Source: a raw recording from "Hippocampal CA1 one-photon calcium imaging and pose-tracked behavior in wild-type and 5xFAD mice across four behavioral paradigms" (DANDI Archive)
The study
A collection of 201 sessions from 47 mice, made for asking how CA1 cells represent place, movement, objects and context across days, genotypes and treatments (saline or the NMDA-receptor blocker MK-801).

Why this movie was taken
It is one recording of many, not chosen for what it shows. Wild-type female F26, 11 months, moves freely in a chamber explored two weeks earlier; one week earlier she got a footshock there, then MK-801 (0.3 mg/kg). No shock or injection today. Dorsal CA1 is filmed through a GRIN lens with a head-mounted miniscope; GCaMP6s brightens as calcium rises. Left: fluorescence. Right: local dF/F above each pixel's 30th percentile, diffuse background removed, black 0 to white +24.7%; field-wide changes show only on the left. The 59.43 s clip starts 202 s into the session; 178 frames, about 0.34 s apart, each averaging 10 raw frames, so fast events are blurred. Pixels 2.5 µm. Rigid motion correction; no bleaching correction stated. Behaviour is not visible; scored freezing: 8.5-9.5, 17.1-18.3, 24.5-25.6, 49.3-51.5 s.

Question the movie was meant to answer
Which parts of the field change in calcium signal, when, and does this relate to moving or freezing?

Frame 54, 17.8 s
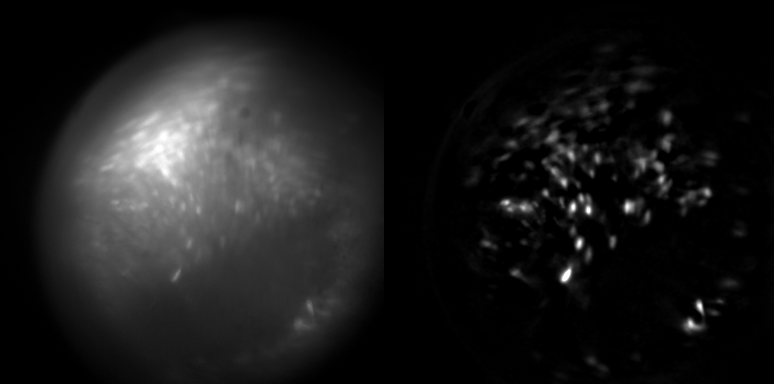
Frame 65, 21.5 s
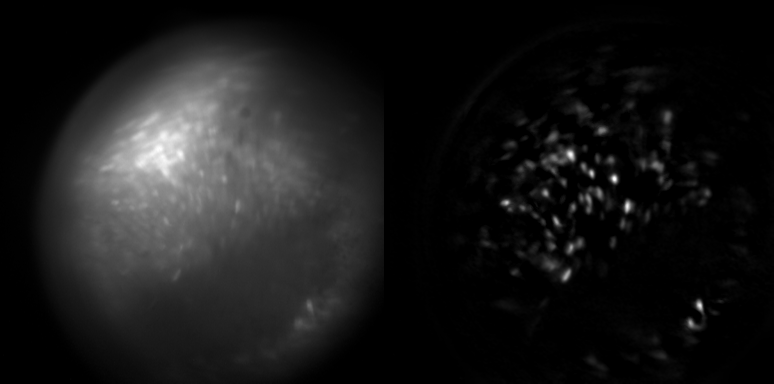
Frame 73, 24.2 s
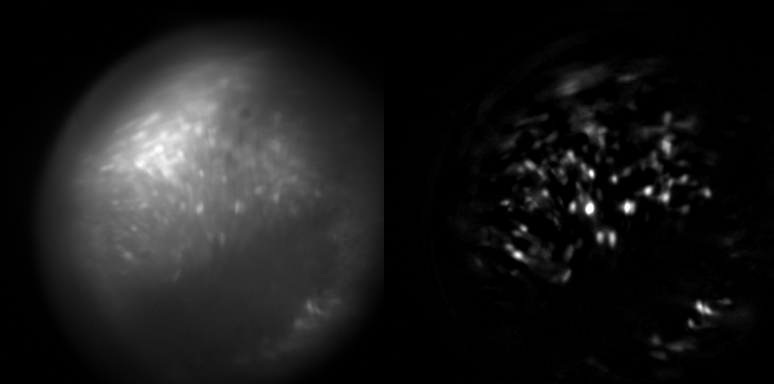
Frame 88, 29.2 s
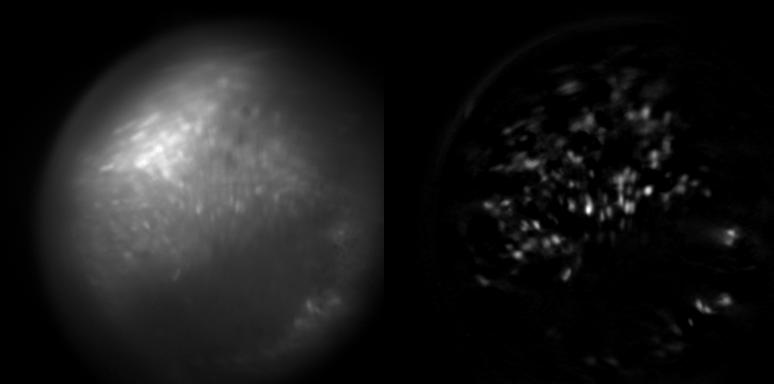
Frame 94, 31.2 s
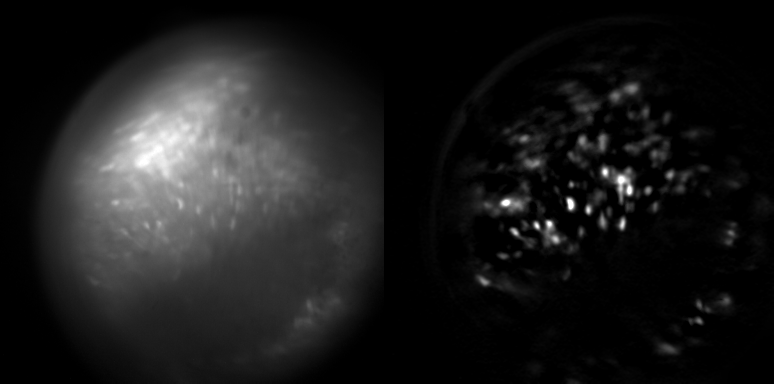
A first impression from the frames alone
One border cell has both of its strong events around a freezing onset. The notes treat the border cell of the second bout and the elongated border cell of the fourth bout as separate, but in the aligned close-ups they share site and diagonal shape. The cell is faint at 16.8 s and very bright at 17.8 s (freezing from 17.1 s). It is bright again at 49.0-49.7 s (freezing from 49.3 s). In between it stays weakly visible, including around the third bout and at 26.9-28.5 s, and it is not seen in the first bout. In both strong events it begins to brighten shortly before freezing is scored. Established: some hippocampal cells prefer immobility, and place cells fire wherever the animal stops. Inference: it could be a stop-related or fear-context cell, or a place cell if she froze twice in one spot. With hundreds of spots and four bouts, some cell should show this by chance.

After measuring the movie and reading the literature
One cell's freezing-time flashes may be chance
One hippocampal cell had its two biggest flashes just before two of four freezing bouts, but it also fired clearly once after a bout had ended and not at the other two starts, so one minute of film cannot separate a freezing link from coincidence.

Two tests that could decide this, the whole-session trace and the animal's position and speed, cannot be run here. What follows concerns 1 cell, 3 strong events and 4 freezing bouts in 1 mouse.

The first reader was right that the bright border cells of bouts two and four are one cell. The soma keeps its centroid within about 1.3 px, its angle and its footprint (correlation about 0.95), and factorisation gives one compact component. Its transients are in raw fluorescence: 60% at 17.8 s and 34% at 49.7 s, starting about 0.6-0.9 s before scored freezing. Neither frame averaging nor the background-subtracted panel could make them, although averaging blurs the lead time.

The account in between misses a third event. The cell decays to 6.5% and then fires to 26% at 27.2 s, starting after bout three had ended. At bout three there is only decay, and at bout one only a diffuse 5% signal of another shape. So 2 of 3 strong events and 2 of 4 onsets coincide.

Is that more than chance? For the cell alone, yes: p=0.006, and only 1.6% of time shifts place two of its three strong events in the windows. But it was picked from a field of 156 spots, where shifted bouts give on average 2.4 with at least its onset preference, against 1 observed. Another count is less comfortable. My first version excluded this cell because its slow rise began early. Corrected, 4 of 120 cells have their two largest events at different onsets, against 1.04 expected; P=0.05, and 0.03-0.17 across variants. None of four other movies shows an excess. I therefore favour coincidence with freezing but do not claim to have shown it.

A pure stopping signal fits poorly: the cell is silent through slow movement at 42-47 s, only decays in the stillest two seconds, and does not follow the coarse motion index significantly (rho -0.26, p 0.17). A place field is possible. A neighbour leads it in two of three events and other cells' patterns are marginally alike (p=0.037), but correlations are tiny and recurring partners barely exceed chance. In the same mouse's first-exposure clip the site shows no cell-like activity, which is ordinary for one minute.

The record reports no such cell; its paper was not found. The nearest work opened, PMC13400744, already shows CA1 place cells coding location in immobility, a subset modulated at state transitions. Nothing here is established beyond that. The cell and its timing are real; the freezing link is unproven.

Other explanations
1. Place cell, the mouse having stopped twice in or near its field (about 30%; overlaps with the above). For: established CA1 physiology; a neighbour 13.5 px away starts about 0.3-0.4 s earlier in the 16.5 and 26.5 s events (2 of 3; the 48 s one is unclear); other cells' patterns at the three events are slightly more alike than shifted triples (mean r 0.043, p 0.037). Against: pairwise r only 0.01-0.08, none outstanding (78th-91st percentile); only 3 other cells rise in all three events, null mean 1.1, 5-95% 0-3. Position untested.
2. Stop/immobility or fear-context cell (about 15%). For: rises before two onsets; the borderline count of; near-silent in the first-exposure clip. Against: 2 of 4 bouts missed, one large event after a bout, no significant motion correlation, no excess in four other movies. First-exposure silence in one minute is weak evidence.
3. Two cells at one site (under 3%): same centroid, angle, footprint.
4. Motion, focus or display artefact (under 2%): GCaMP6s-like rise and decay in raw pixels, compact soma, largest correction 2.7 px.
5. Leakage from the neighbour (under 3%): separable, with different onset times.

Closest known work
Nearest: PMC13400744 (opened, selected passages). CA1 place cells keep coding location during awake immobility, mainly through a subset that raises firing at behavioural-state transitions. Same: CA1, immobility, transitions. Differs: head-fixed, electrophysiology, whisker-pad motion onset during immobility rather than freezing onset, known position, many events.
PMC6608968 (opened, passages): CA1 'trace cell' calcium activity correlates with freezing. Differs: tone-cued, 10-s bins, no bout-onset alignment.
PMC10598272 (opened, passages): reuniens axons in CA1 ramp AFTER freezing starts. Differs: axons, head-fixed VR.
PMC12405281 (opened, passages): one-photon CA1 imaging in 5xFAD fear conditioning; passages read give freezing as percentages, no bout-aligned cell.
PMC12933062 (search opening only): CA1 place cells lack topography; bears on the neighbour pair.
Left as new: nothing established; at most an untested pre-freezing rise in 1 cell, 2 of 4 bouts.

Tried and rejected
Population rise rate around onsets: no increase in main (p 0.54) or the other four.
First top-two-event count: replaced by a check because it excluded the target cell; the replacement is less favourable to chance.
First-exposure movie: field registered (r 0.62, offset 5-6 px, about 1 deg). Registered site maximum 6.1% at 13.1 s; 5.6% median and 8.5% maximum over neighbouring offsets, before that clip's first bout at 21.1 s; no cell-like spot.
Side lead, not claimed: ensemble patterns at freezing onsets resemble each other more than random times in main, first exposure and the saline mouse (best lag per movie, p about 0.005-0.009), not in two others; ten lags and five movies tried. In main it rests on bouts 1-2 (r 0.31-0.32) and vanishes when bout 2 is dropped. The target cell is silent at bout 1.
Not done: whole-session trace, position, 5xFAD movie.

